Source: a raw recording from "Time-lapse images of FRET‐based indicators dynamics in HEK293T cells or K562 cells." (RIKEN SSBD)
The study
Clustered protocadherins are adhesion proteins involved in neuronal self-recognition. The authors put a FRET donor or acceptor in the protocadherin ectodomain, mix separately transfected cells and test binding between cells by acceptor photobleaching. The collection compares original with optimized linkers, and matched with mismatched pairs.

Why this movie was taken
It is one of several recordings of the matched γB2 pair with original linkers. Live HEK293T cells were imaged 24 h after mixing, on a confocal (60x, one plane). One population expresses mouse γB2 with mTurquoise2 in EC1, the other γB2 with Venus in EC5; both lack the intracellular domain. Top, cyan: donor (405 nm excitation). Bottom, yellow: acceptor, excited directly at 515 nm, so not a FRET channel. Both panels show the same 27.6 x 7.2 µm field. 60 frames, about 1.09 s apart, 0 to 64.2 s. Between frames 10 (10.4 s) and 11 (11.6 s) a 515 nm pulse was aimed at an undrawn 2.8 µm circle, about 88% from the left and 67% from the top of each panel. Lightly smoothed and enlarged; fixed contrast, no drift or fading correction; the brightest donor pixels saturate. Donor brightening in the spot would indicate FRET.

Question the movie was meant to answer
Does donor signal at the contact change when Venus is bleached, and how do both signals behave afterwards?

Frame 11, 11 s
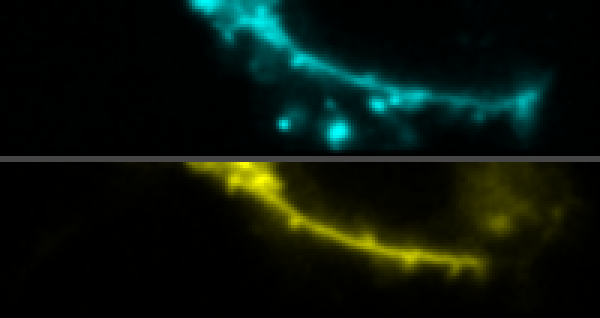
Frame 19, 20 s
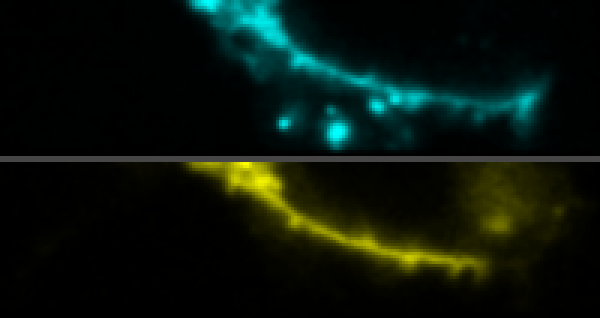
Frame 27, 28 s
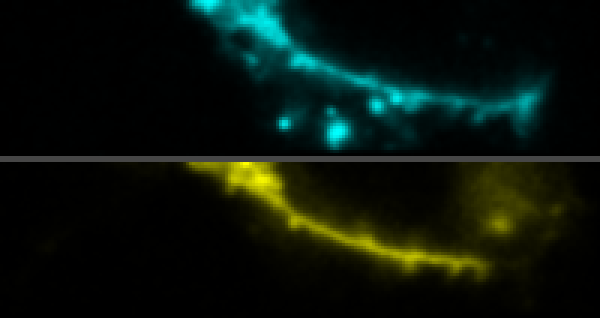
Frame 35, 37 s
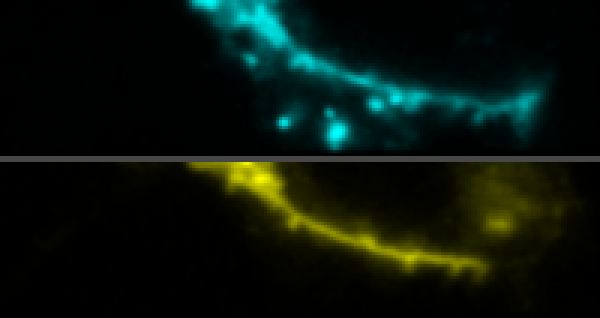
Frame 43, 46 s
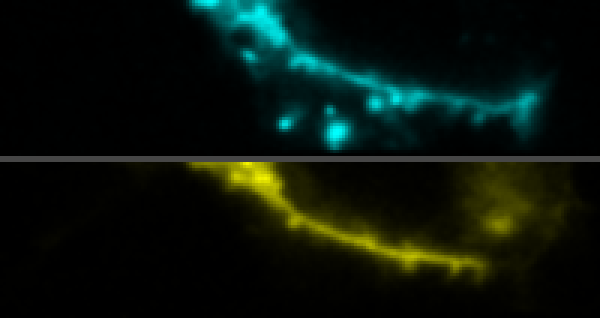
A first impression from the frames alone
The acceptor γB2 boundary stays fixed for 53 s without the intracellular domain. Frames: the Venus edge stays within about 0.15 µm and the bleached stretch remains dark. Established: a free membrane protein would usually blur such an edge by micrometres in this time, and trans-bound LI-cadherin recovers within minutes in HEK293 contacts. Inference: ectodomain binding plus cis packing may form a nearly solid assembly without the γB2 intracellular domain. The edge ends at a spur, so a local membrane barrier is another possibility, and supply to the tip is limited.

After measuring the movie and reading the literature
Tailless protocadherin hardly moves within cell contacts
In all six recordings measured, a bleached stretch of a cell-cell contact made of a neuronal adhesion protein lacking its inner tail stayed dark for about 50 seconds despite bright protein beside it, so most of this protein hardly moves there; why is untested.

What holds the protein in place is untested: these movies include no cis or trans mutant, full-length protein, mismatched pair or clean bleach on contact-free membrane. What can be shown is how little it moves.

Protocadherin γB2 was imaged without its intracellular domain. The first reader noted that the bleached end of the contact stays dark with a fixed edge, and the pixels confirm it. The Venus edge has a sigma of 0.34 µm after the pulse and 0.31 µm at the end, shifts by at most 0.16 µm, and the bleached centre stays at 12% of its starting value after fade correction. Contact inside the circle has regained 1%. If γB2 moved like LI-cadherin, only about 2% of it could be mobile. This is a single confocal plane; smoothing can hide growth of about 0.2 µm or less but cannot keep a gap dark.

The main movie is bleached at a tip beside a spur, so supply is limited. All five other movies opened also keep a dark gap, making 6 of 6 contacts. In three of them both flanks were fitted and fluorescent protein was available from both sides; in two more Venus lies on both sides but the test is less complete. Where fade-corrected, the centre regains about 0-6% of its loss. Immobility is not absolute: two of eight fitted edges broaden, at 0.001 and 0.0024 µm²/s, both in contacts that were themselves moving.

The donor gives mixed support. Its brightening in the gap persists in three of five movies measured, declines slightly in a fourth, and more than halves in the main movie, from 1.21 to 1.09. That speaks against a wholly static pairing at this tip, or reflects tip movement. A dim, donor-poor rim in the main movie regained about 60-70% of its loss, so recovery was detectable there, but that light may be partly cytoplasmic.

The preferred cause, trans binding plus cis packing of ectodomains, is an inference. The nearest paper opened reports that γB4 without its intracellular domain forms an ordered zigzag array at contacts of HEK293 cells. LI-cadherin flows in contacts, and E-cadherin loses its specific immobile fraction without its tail, while Celsr1 is similarly still. Slow, crowded trans dimers without a lattice remain possible.

The source paper, PMC8593154, probably shows the flat Venus trace (Fig. 2d caption) but does not discuss mobility in the text read. What is left as new is a live mobility measurement of a tailless protocadherin. Two papers I tried to open were unavailable. I put the ectodomain-only reading at about even odds or slightly better.

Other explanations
1. Barrier at the spur or limited supply to the tip: in 3 of 3 contacts with both flanks fitted, and in 2 more with Venus on both sides, the gap also stays dark. Under 5% as the general cause; it may add to the main movie.
2. Very slow diffusion of trans dimers without a cis lattice (crowding at high expression, close membrane apposition): not excluded; the broadening in other7 and other2 fits it as well as it fits contact motion. About 27%.
3. Immobility everywhere on these cells (membrane fence, low temperature): the donor-poor rim regains about 60-70%, but in one movie, with dim signal that may be cytoplasmic. Weakly disfavoured, about 8%.
4. Cross-linking by the full-power pulse: untested. Stable Venus puncta outside the gap do not rule it out. About 5%.
5. Display, smoothing or fading artefact: fixed contrast, fade corrected, single plane; rejected.

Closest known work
Nearest: PMC11830823 (opened, passages read): γB4 without the intracellular domain forms an ordered zigzag array at contacts of transfected HEK293 cells; full-length γB4 does not. Same family, deletion and cell type; static electron microscopy. Left as new: a live mobility measurement, in another isoform.
PMC7857726 (opened, passages): Celsr1 is about 14% mobile at borders, 51% in a putative cis mutant. Same low mobility; different cadherin.
PMC3478510 (opened, passages): LI-cadherin in HEK293 contacts recovers fully within minutes, D 0.124 µm²/s, explained by weak cytoplasmic coupling and fast trans unbinding. Opposite outcome.
PMC4728362 (opened, passages): deleting the E-cadherin tail reduces its immobile fraction to that of a non-functional mutant (about 31% against 59%). Opposite outcome.
PMC8593154 (opened): source of the movies.
PMC3847041, PMC4660814, PMC10544333 (opened by keyword): no match for the bleaching/mobility words. PMC8901172: matched only SPR immobilization.
PMC9407605 and PMC6736547 could not be opened.

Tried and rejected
Edge fits in moving contacts (other2, other6, other7) were noisy (single sigma values up to 0.69 µm), so a diffusion fit with free shift and mobile fraction was added. For other2 and other7 this prefers some motion: D = 0.01 with f about 0.47, D = 0.003 with f about 0.9, or D = 0.124 with f 0.10-0.14, over almost none; contact motion confounds it. Some low-D fits gave f above 1, which is unphysical. The per-pixel recovery map was dominated by contact movement and used only qualitatively. The donor-dim Venus side of other6 was not used as a contact-free control because donor extends along part of it.

